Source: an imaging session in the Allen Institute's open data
# Each picture sets its own standing pattern among the inhibitory cells of mouse visual cortex

A picture that flashes for a quarter of a second might be expected to give the inhibitory neurons of visual cortex a quarter of a second of work. In this mouse, the flash-by-flash response was the smaller part of their calcium signal. Each picture, repeated over many seconds, moved that signal to a particular level in nearly every cell and kept it there through the grey pauses between flashes.

The pictures did not share the cells evenly. A third of the cells were most active for one picture, and that picture left the circuit looking most as it did in front of a blank screen. Another picture slowly recruited a group concentrated at the top of the cortex. These two pictures evoked the weakest flash responses of the eight, yet the whole population was more active during the first than during any other. Much of what looks like a preference in these cells may be a release from suppression.

## The circuit and the experiment

Other work has divided cortical inhibition among a few families of cells. Parvalbumin cells inhibit the cell bodies of excitatory neurons, and somatostatin cells inhibit their dendrites. VIP cells mainly inhibit somatostatin cells, which inhibit them in return. Layer 1, just under the surface, holds further inhibitory cells, many marked by the gene NDNF. Because these families inhibit one another, a stimulus can raise a cell's activity by exciting it or by failing to recruit its inhibitors.

Here the calcium indicator jGCaMP8s was expressed across all inhibitory families in a male mouse four and a half months old, head-fixed on a running disc. Eight planes of primary visual cortex, 32 to 276 µm deep, were imaged about 11 times a second for an hour. Counting cells seen in two planes once, and leaving out those at the drifting edge of the field, gives 416 cells. Their molecular identities are unknown here, so every assignment to a family below is a guess. Activity is given as ΔF/F, the percentage rise in fluorescence over baseline.

The mouse was still in training on a change-detection task. One of eight natural pictures, called A to H here, appeared for 0.25 s every 0.75 s, with grey between. After a run of repeats, typically 14, the picture changed, and a prompt lick earned water. No flashes were omitted. The mouse caught 62% of changes in the first half hour and 32% in the second, and licked at 10% of comparable unchanged flashes.

It was also a keen runner, moving 82% of the time and braking to lick. In the second half hour it broke into sprints, spinning the disc at over 80 cm/s, during which it answered none of 32 changes.

## Two groups take turns, and trade places with depth

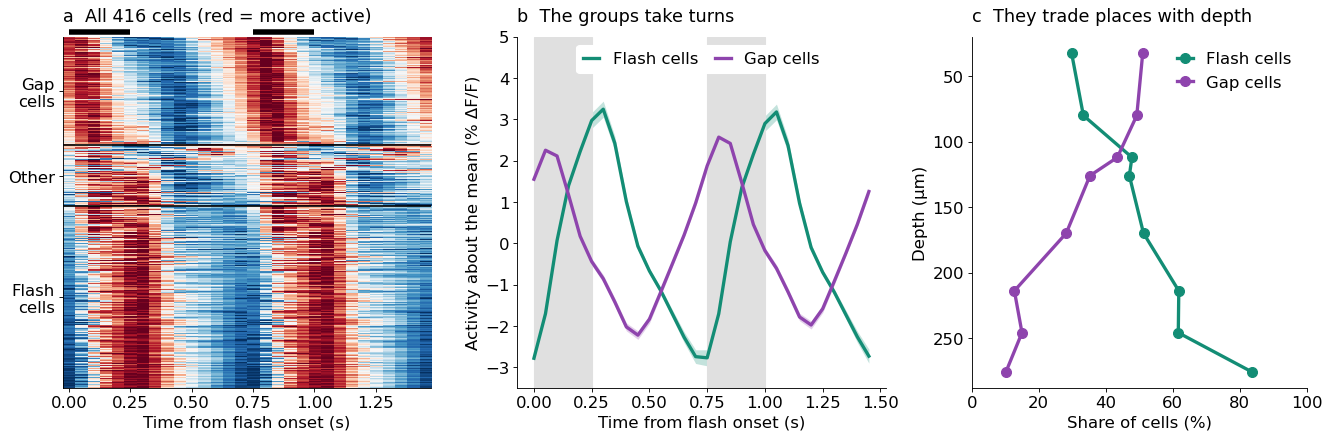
*Average activity over two flashes (black bars in a, shading in b), and the share of each group at each depth.*

About half of the cells (215, or 52%) rose with each flash and peaked 0.3 s after its onset. These are the flash cells. Another 128 (31%), the gap cells, climbed during the grey pause, beginning about 0.3 s before the next picture, and turned downward within about 0.1 s of its arrival. The remaining 73 did both or neither. The groups are the ends of a continuum, but a cell's behaviour was repeatable across runs.

Gap cells made up 51% of the cells at 32 µm and only 10% at 276 µm. Flash cells went the other way, from 30% to 84%. The two were equally common at about 110 µm.

In all, 85 cells (20%) fell significantly during the flash. That count depends on subtracting the glow of the surrounding mesh of processes, the neuropil, which brightens with each flash; only 32 of them dimmed without the subtraction. The climb during grey is more secure. It was significant in the uncorrected signal of 98% of gap cells, at a time when their neuropil was flat.

VIP cells in this task are known to ramp between familiar pictures and to be suppressed at picture onset (Garrett et al., 2020, eLife). The gap cells probably include VIP cells and, given their depth, layer 1 cells, while the flash cells are probably mostly parvalbumin and somatostatin cells. The ramp need not be a prediction of the next flash. Recovery from the inhibition left by the last one would look the same.

## Nearly every cell holds a level that depends on the picture

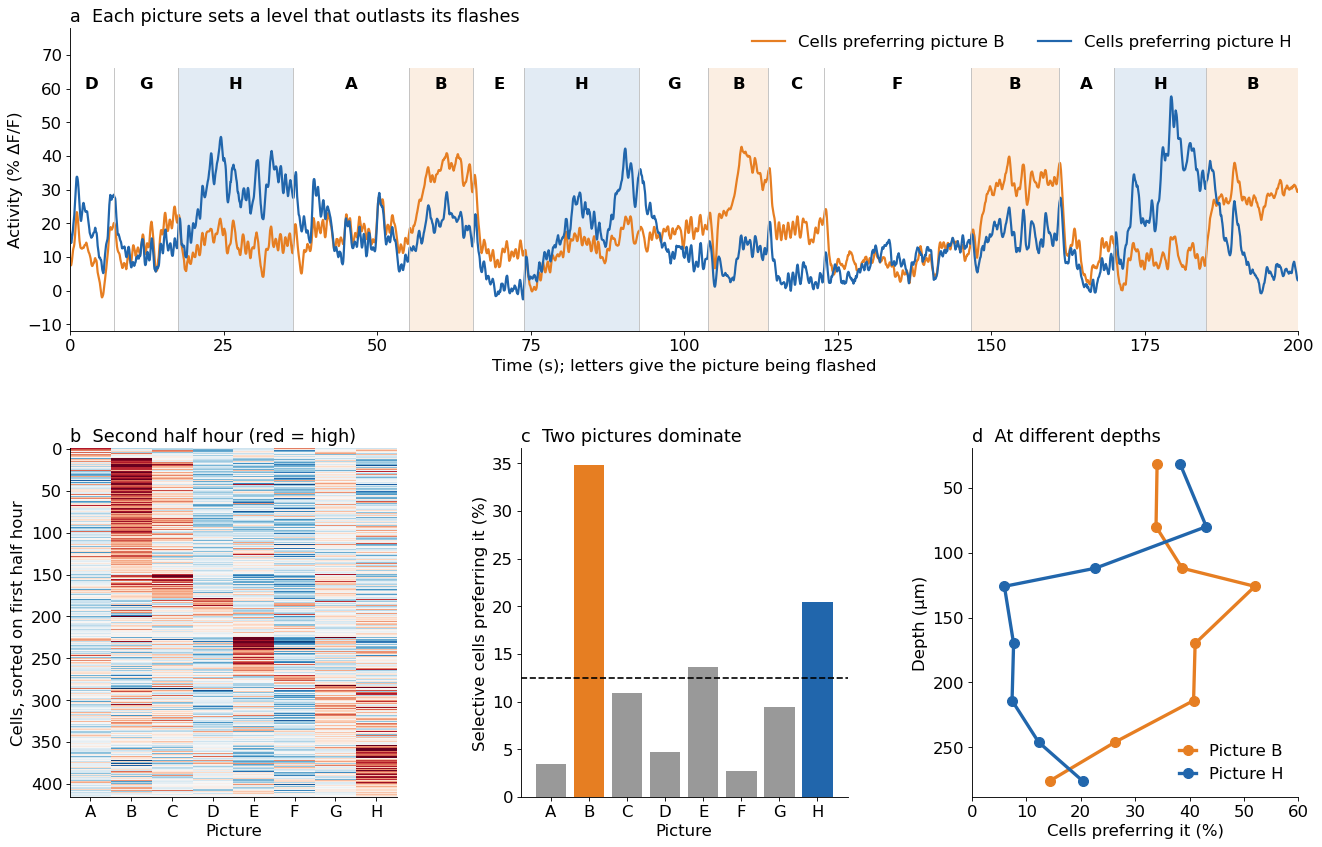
*Panel a shows a 200 s stretch rich in pictures B and H, with cells chosen from the rest of the session. The dashed line in c marks an even share.*

From the fifth flash of a run onward, the average activity of 405 cells (97%) depended on which picture was being repeated. In the median cell, picture identity explained 32% of the variation between runs, against 3% when the picture labels were shifted in time. The difference between a cell's best and worst pictures, measured on runs not used to choose them, was a median 16% ΔF/F. Its average swing within a flash cycle was only 4%.

The pattern survived the pause. Activity late in the grey period identified the picture on 98% of flashes in the second half hour, using patterns from the first. Accuracy was also 98% during sprints, so the pattern does not need the mouse to be doing the task. Allowing for running, licking, reward and slow drift left 94% of selective cells with the same favourite.

Preferences were largely stable. A cell's profile across the eight pictures correlated at a median 0.82 between the two half hours, and 60% of cells kept their favourite, where chance would give 18%. Random halves of the session agreed somewhat better (0.90 and 69%), which points to a modest real drift. Gap cells were less stable than flash cells (0.74 against 0.85).

Calcium outlasts spikes, so a held level does not prove continuous firing. In firing estimated from the fluorescence, the picture and the flash cycle mattered about equally. In flash cells the level rose with the size of the flash response (median correlation across pictures 0.51), as expected if calcium simply piles up. In gap cells it followed even their own ramp only weakly (0.25). Their level more probably reflects how much background firing each picture permits.

## The most popular picture resembles a blank screen

Picture B (number 62 in the Allen set) was the favourite of 141 cells, 35% of the selective ones and nearly three times an even share. About 40% of them were flash cells and a third were gap cells. The group stood at 29% ΔF/F during B and 12% during the other pictures. The mouse's running does not explain this. It averaged 39 cm/s during B, within the range for the other pictures, and the difference held whether it stood, ran or sprinted.

Yet B was a poor driver of flash responses. Flash cells rose by 4.4% to each flash of B and 3.7% to H, compared with 5.2 to 6.8% for the other six pictures. Gap cells showed the reverse, standing at 22 to 23% during B and H and at 11 to 18% otherwise.

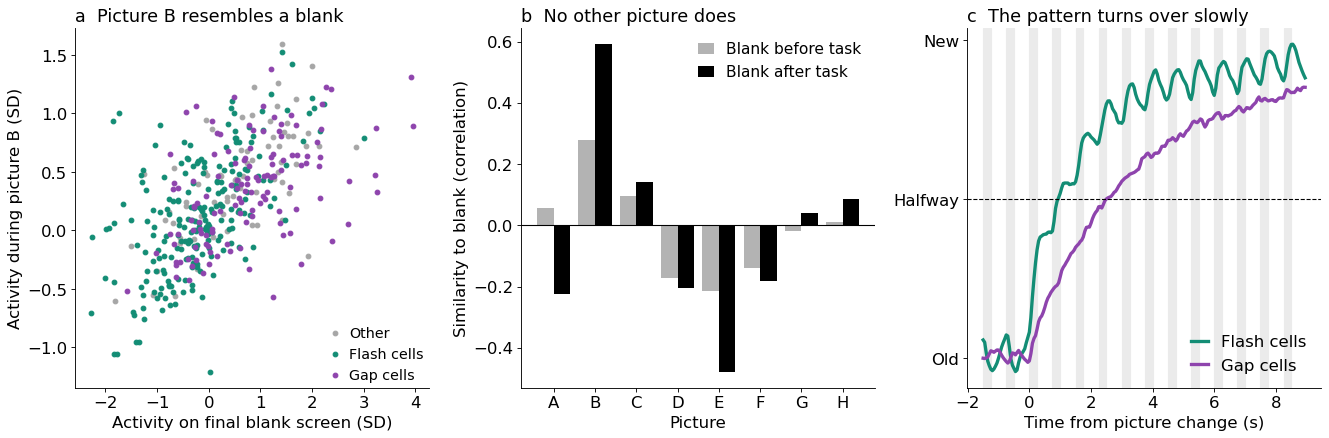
*In a, each dot is a cell, measured against its average during pictures in units of its own standard deviation. Panel b compares every picture with the blanks. Panel c follows the population's calcium pattern through a picture change.*

When the flashes ended, the mouse sprinted on for 20 s before a presumably blank screen. The B cells rose to 36%, higher than for their favourite picture, and 81% of them were more active than during pictures seen while sprinting. Across all cells, the pattern during B correlated with the pattern during the blank at 0.5 to 0.6. No other picture exceeded 0.14. A smaller group mirrored this: 40 cells, mostly flash cells, were least active during B, and 35 of them also fell on the blank.

Three results limit this reading. In the 20 s blank before the task, when the mouse moved slowly, B was again the closest picture, but the correlation was only 0.1 to 0.3, depending on the baseline, and the B cells were not elevated. Across all eight pictures, the inverse relation between flash response and gap-cell level was only suggestive (correlation −0.66, p = 0.07). And flash cells as a whole were not quiet during B. Their small rises started from a raised floor, and their average level was as high as for any picture.

It is known that VIP cells favour weak, low-contrast stimuli, especially during running, whereas somatostatin cells favour strong ones (Millman et al., 2020, eLife). A plausible guess is that B offers little contrast to this patch of cortex. It would then fail to recruit a subset of flash cells that normally restrains the B group, leaving that group free to follow the drive that comes with running. The pictures themselves were not available to check this.

## A second picture slowly recruits the top of the cortex

Picture H (number 85) was the favourite of 83 cells, and they were unevenly placed. In the two shallowest planes, in or at the border of layer 1, 41% of selective cells preferred it. From 126 µm down, 11% did. This was more than a by-product of gap cells being shallow, because among gap cells alone the shares were 56% and 14%. The depth difference appeared in both half hours.

Across all cells, the pattern for H was unrelated to the final blank (correlation 0.09), but the H group held two kinds of cell. Nearly half were flash cells that seemed to be excited by H. They rose by 16% when it first appeared, against 9% for other new pictures, and sank to baseline on the blank. The other half, mostly shallow, were gap cells that needed no picture at all. In the sprinting mouse they stood at 53% during H, 19% during other pictures and 48% on the blank. H happened to be the last picture shown, but they were still high more than 15 s later.

The group's level built slowly, from 14% on the second and third flashes to 26% on the seventh to tenth. The low start owes much to the mouse stopping to drink: it was 9% after caught changes and 21% after missed ones. In the 12 runs that lasted beyond twenty flashes, or 15 s, the level reached 36%. The B cells had nearly levelled off by the tenth flash.

In auditory cortex, NDNF cells of layer 1 deliver prolonged inhibition to the tips of excitatory dendrites and are themselves tightly controlled by somatostatin cells (Abs et al., 2018, Neuron). If the shallow gap cells that prefer H are of this kind, H may, like a blank, recruit little of the inhibition that holds them down. B barely raised them, so the two pictures may release different groups.

## A change registers at once, but the old calcium pattern lingers

Averaged over the hour, a new picture raised the response of flash cells from 5.3% to 8.1%, and the increase was significant in 82 of the 215. It also weakened the next ramp of the gap cells, from 5.1% to 1.7%, even on changes that the mouse ran through without licking.

The response to a change was slightly larger when the mouse caught it than when it missed (8.8% against 7.4%). That difference disappeared once picture, running speed and time in the session were taken into account. The boost probably reflects fresh, unadapted input, and gives no evidence of a decision signal.

The standing pattern moved much more slowly. Flash cells were halfway from the old picture's pattern to the new one after about 1 s. Gap cells took about 2.5 s to get halfway and 5.5 s to cover three quarters of the distance. Caught and missed changes followed similar courses.

Much of this lag may be calcium clearing slowly. Firing estimated from the fluorescence switched almost completely on the first flash in flash cells. In gap cells it started near the midpoint and kept shifting for about five flashes. A slow change in the gap cells' firing is therefore possible, but its duration is uncertain.

## Movement sustains the activity, and drinking interrupts it

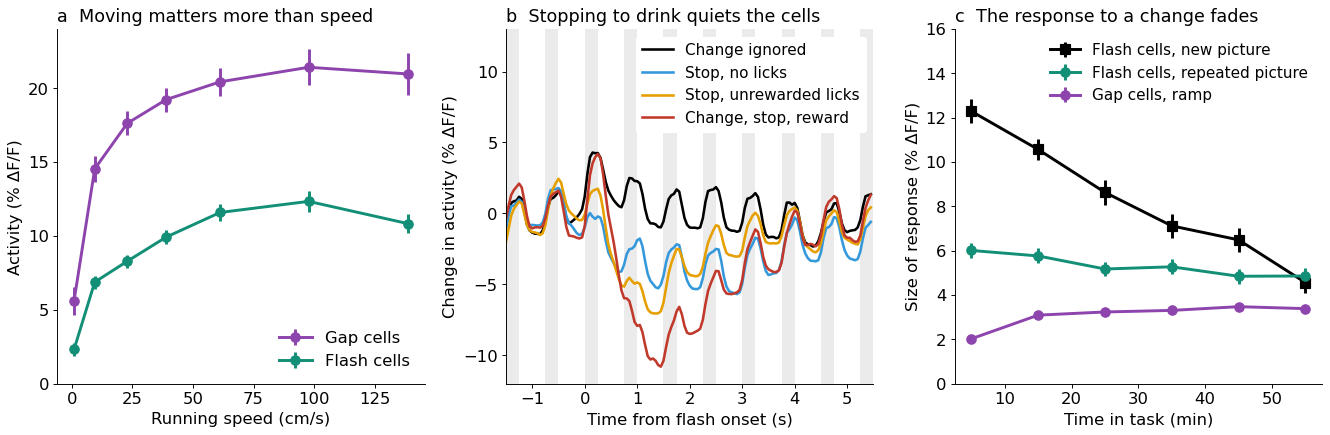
*Activity against running speed (a), the average of all cells around four kinds of event (b), and responses across the hour (c). Error bars are standard errors across cells.*

Running raised activity in 319 cells (77%) and lowered it in 19. Most of the effect came with the first steps. The population averaged 3% ΔF/F at a standstill, 11% at 3 to 15 cm/s, and 15 to 16% at all speeds from 50 to beyond 120 cm/s. The gap cells' ramp was 1% in the standing mouse and 3 to 5% in the moving one. It was undiminished during sprints, which argues against its being preparation to lick. Locomotion is known to raise the activity of VIP, somatostatin and parvalbumin cells alike during visual stimulation (Pakan et al., 2016, eLife).

The sharpest fall followed success. After a caught change, 347 cells (83%) lost activity and only 8 gained. The population dropped from 13% to 2% within about a second of the water arriving and took some 4 s to recover. Cells dimmed at every depth and in the uncorrected signal, whereas a shift of focus should have brightened many of them.

Braking explains about half of this, perhaps somewhat more. Averaged over 0.75 to 2.25 s after the change, the fall was 8.4 percentage points. The relation between running and activity at other times predicted roughly 4 to 6 of them. Stops without licking gave 3.7, stops with unrewarded licks 4.9, and ignored changes almost none. The remainder could belong to reward, to sustained licking or to closing of the eyes.

This is notable because reward activates most VIP cells across the cortex in mice learning an auditory task (Szadai et al., 2022, eLife). No such burst dominated here. For a mouse that runs almost constantly, collecting water means stopping, and the lost drive from movement may hide any reward signal.

## Over the hour, a change stops standing out

In the first ten minutes, flash cells answered a new picture with a rise of 12.3%, more than twice the 5.6% for the repeat before it. The boost then shrank steadily, and in the last ten minutes it was gone (4.6% against 4.8%). It declined for all eight pictures and at every depth. Even on caught changes it fell from about 5 points in the first half hour to 2 in the second. Changes during sprints evoked little boost, but no less than expected so late in the session. Each picture was flashed over 500 times, so lasting adaptation may leave none of them fresh.

The two rhythms also shifted, in opposite directions and on two timescales. Within 64 long runs of one picture, the response of flash cells fell from 6.5% on flashes five to eight to 5.1% after the sixteenth. The ramp of gap cells grew slightly, from 3.3% to 3.9%.

Between the first and last ten minutes, with picture, running and licking allowed for, the response to repeats fell by 21%, declining in 81% of flash cells. The ramp grew by about 70%, increasing in 86% of gap cells, with more than half of the growth in the first twenty minutes.

Bleaching is an unlikely cause, since the flash cells ended the hour slightly brighter and the two groups changed in opposite directions. The neuropil's flash response fell by about a third, so the decline extended to the surrounding inhibitory processes. Weaker flash-driven inhibition might let the gap cells rebound further. A gradual change in arousal, thirst or pupil size could also produce these hour-long trends.

## What this session suggests

In this one mouse, the inhibitory cells of upper visual cortex had a fast rhythm set by the flashes, a standing pattern set by the picture, and an overall level that followed movement. A single idea could connect them: movement pushes most inhibitory cells upward, and each picture, through the flash cells it recruits, determines which of the others are held down. That remains a hypothesis, because no connections or excitatory cells were measured. It predicts that the B cells will prove rich in VIP cells, that the shallow H cells will carry layer 1 markers, and that silencing somatostatin cells will make the other pictures look more like B.

